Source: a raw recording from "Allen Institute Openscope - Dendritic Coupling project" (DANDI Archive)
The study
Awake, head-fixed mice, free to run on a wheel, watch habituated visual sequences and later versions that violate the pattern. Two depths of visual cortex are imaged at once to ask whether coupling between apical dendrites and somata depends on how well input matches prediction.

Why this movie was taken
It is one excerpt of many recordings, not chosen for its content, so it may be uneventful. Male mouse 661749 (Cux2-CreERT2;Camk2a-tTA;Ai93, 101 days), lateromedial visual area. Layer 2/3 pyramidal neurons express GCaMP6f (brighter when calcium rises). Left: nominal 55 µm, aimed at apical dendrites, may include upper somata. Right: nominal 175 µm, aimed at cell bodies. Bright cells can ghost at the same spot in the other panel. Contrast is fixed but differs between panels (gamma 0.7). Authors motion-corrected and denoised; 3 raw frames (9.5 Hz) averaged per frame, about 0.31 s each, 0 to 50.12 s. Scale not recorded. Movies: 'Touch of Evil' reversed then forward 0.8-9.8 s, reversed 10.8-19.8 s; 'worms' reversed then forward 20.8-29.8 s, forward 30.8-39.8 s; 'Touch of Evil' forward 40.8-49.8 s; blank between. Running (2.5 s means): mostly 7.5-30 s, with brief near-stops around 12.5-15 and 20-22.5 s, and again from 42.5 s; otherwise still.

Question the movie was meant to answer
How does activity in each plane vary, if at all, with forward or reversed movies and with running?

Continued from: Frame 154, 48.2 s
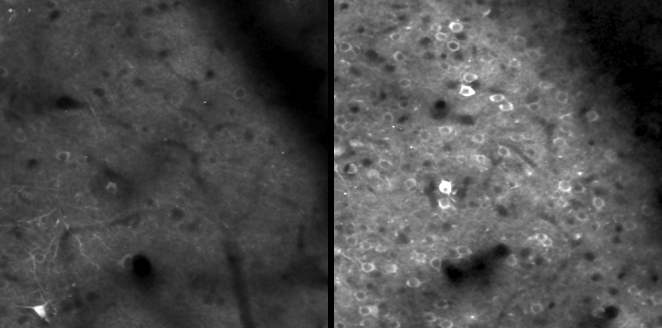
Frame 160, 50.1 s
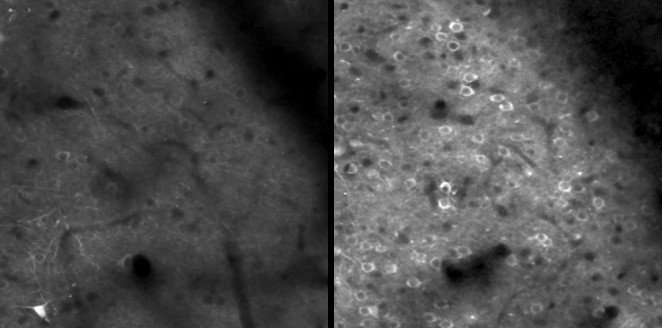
The late burst cluster is now in recovery: the deep neurons stop firing strongly and clear their calcium before the forward "Touch of Evil" clip ends, while the mouse keeps running. The upper of the paired somata opens from a nearly filled cell into a clear ring by 48.5 s, then dims steadily to 50.1 s. Its lower process is mostly lost by about 49 s, consistent with faster clearance from a thin neurite, though a short hooked piece lingers. The lower soma above the round vessel matches its neighbour by about 49.2 s. Pinpoints in the left part also fade, probably as boutons clear calcium.

Shallow dendrites are active while these somata recover. The small patch beside one dendrite of the spray flares at 48.5 s and more strongly at 49.2 s, and part of another branch brightens with it from 49.2 to 49.8 s. No deep cell flares in step, so local dendritic input or a parent cell outside the view could drive them. The ring above the paired soma fades alongside it, as a ghost should.

The frame after clip offset at 49.8 s shows no shared response, but the recording ends too soon to exclude one. Overall, sparse bursts and occasional small clusters occur in both clip directions, at rest and running. No consistent tuft-soma coupling is established; that would need traced dendrites and repeated trials.

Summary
Layer 2/3 pyramidal neurons in this awake mouse fire sparsely. GCaMP6f turns their spikes into calcium transients against resting rings and nearly steady neuropil. Early on the population was quiet, apart from a shallow dendrite that flared with a thicker soma or trunk at 6.9 s. About seven deep structures then fired together at 11.0 to 11.7 s, just after a clip began, followed by single bursts and a smaller coincidence at 15.4 s. A cell at the upper edge fired repeatedly. Thin processes, probably boutons or dendrites, lit up in sets at 18.3, 26.8, 28.4 and 47.0 s, usually fading faster than somata. Several neurons fired around 29 to 31 s, one for over a second, while a single shallow branch brightened. A lull followed to about 33 s, then bursts resumed from 34.4 s while the mouse was still. A last dense cluster at 47.0 to 47.9 s cleared by 50.1 s. In the shallow plane two somata each fired more than once, and a few dendrites of the spray were active from 38.8 s on, while most of it stayed steady.

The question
The movie answers this only partly. Activity varied mainly cell by cell, with small clusters. Deep bursts occurred in reversed (14.2, 15.4 s) and forward clips, in blanks (10.4, 40.0 s), and both running (47.6 s) and still (34.4, 38.8 s). Small groups brightened near two of the five clip onsets, one reversed (10.8 s) and one forward (40.8 s), but none did so at the others, so an onset response is possible but inconsistent. Deep transients began about twice as often in running stretches (about 11 against 5 per 2.5 s), which fits modest arousal modulation. Yet another recording of this mouse, entirely at rest, also has many transients and clusters, and in other work the sign of running's effect differs between visual areas (PMC8967903). The neuropil glow drifts by about 5 per cent in both planes together, much as it does in that resting recording, so it is not evidence for running. Shallow events occurred running (22.7, 29.3, 47.6 s) and still (6.9, 39.1 s). Direction and running are confounded: the fully reversed clip came mostly with running, the forward "worms" clip with stillness. Two deep somata brightened with a nearby process, but tuft-soma coupling cannot be judged because no tuft was traced to its soma.

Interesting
1. A beaded neurite set in the left deep plane recurs at 18.3, 28.4 and 47.0 s, and two shallow points brighten within about two frames of it each time. It may be one axon spanning both depths whose boutons fire together. Confidence is fairly high for a shared source, low for its origin. Correlating these points over the session, then reconstructing the arbor from a volume stack, would test this.

2. The deep soma left of the large vessel fired for about a second or more from 29.3 s, but only briefly at 40.0 and 41.9 s. Its process brightened clearly with the long episode and only slightly with the short ones, as if dendritic calcium grows with burst length. The difference in duration is fairly sure, its cause is not. Repeated clips with matched running, or targeted electrical recording, would help.

3. One shallow branch brightened near 29.9, 39.4, 45.1 and 47.6 s. The first overlapped that soma's long burst, but the second began before the soma fired and the last two came without it. It could be local dendritic events or the dendrite of another cell. Confidence is high that it is real, low on mechanism. Sparse labelling with simultaneous imaging of the traced branch and its soma would separate them.

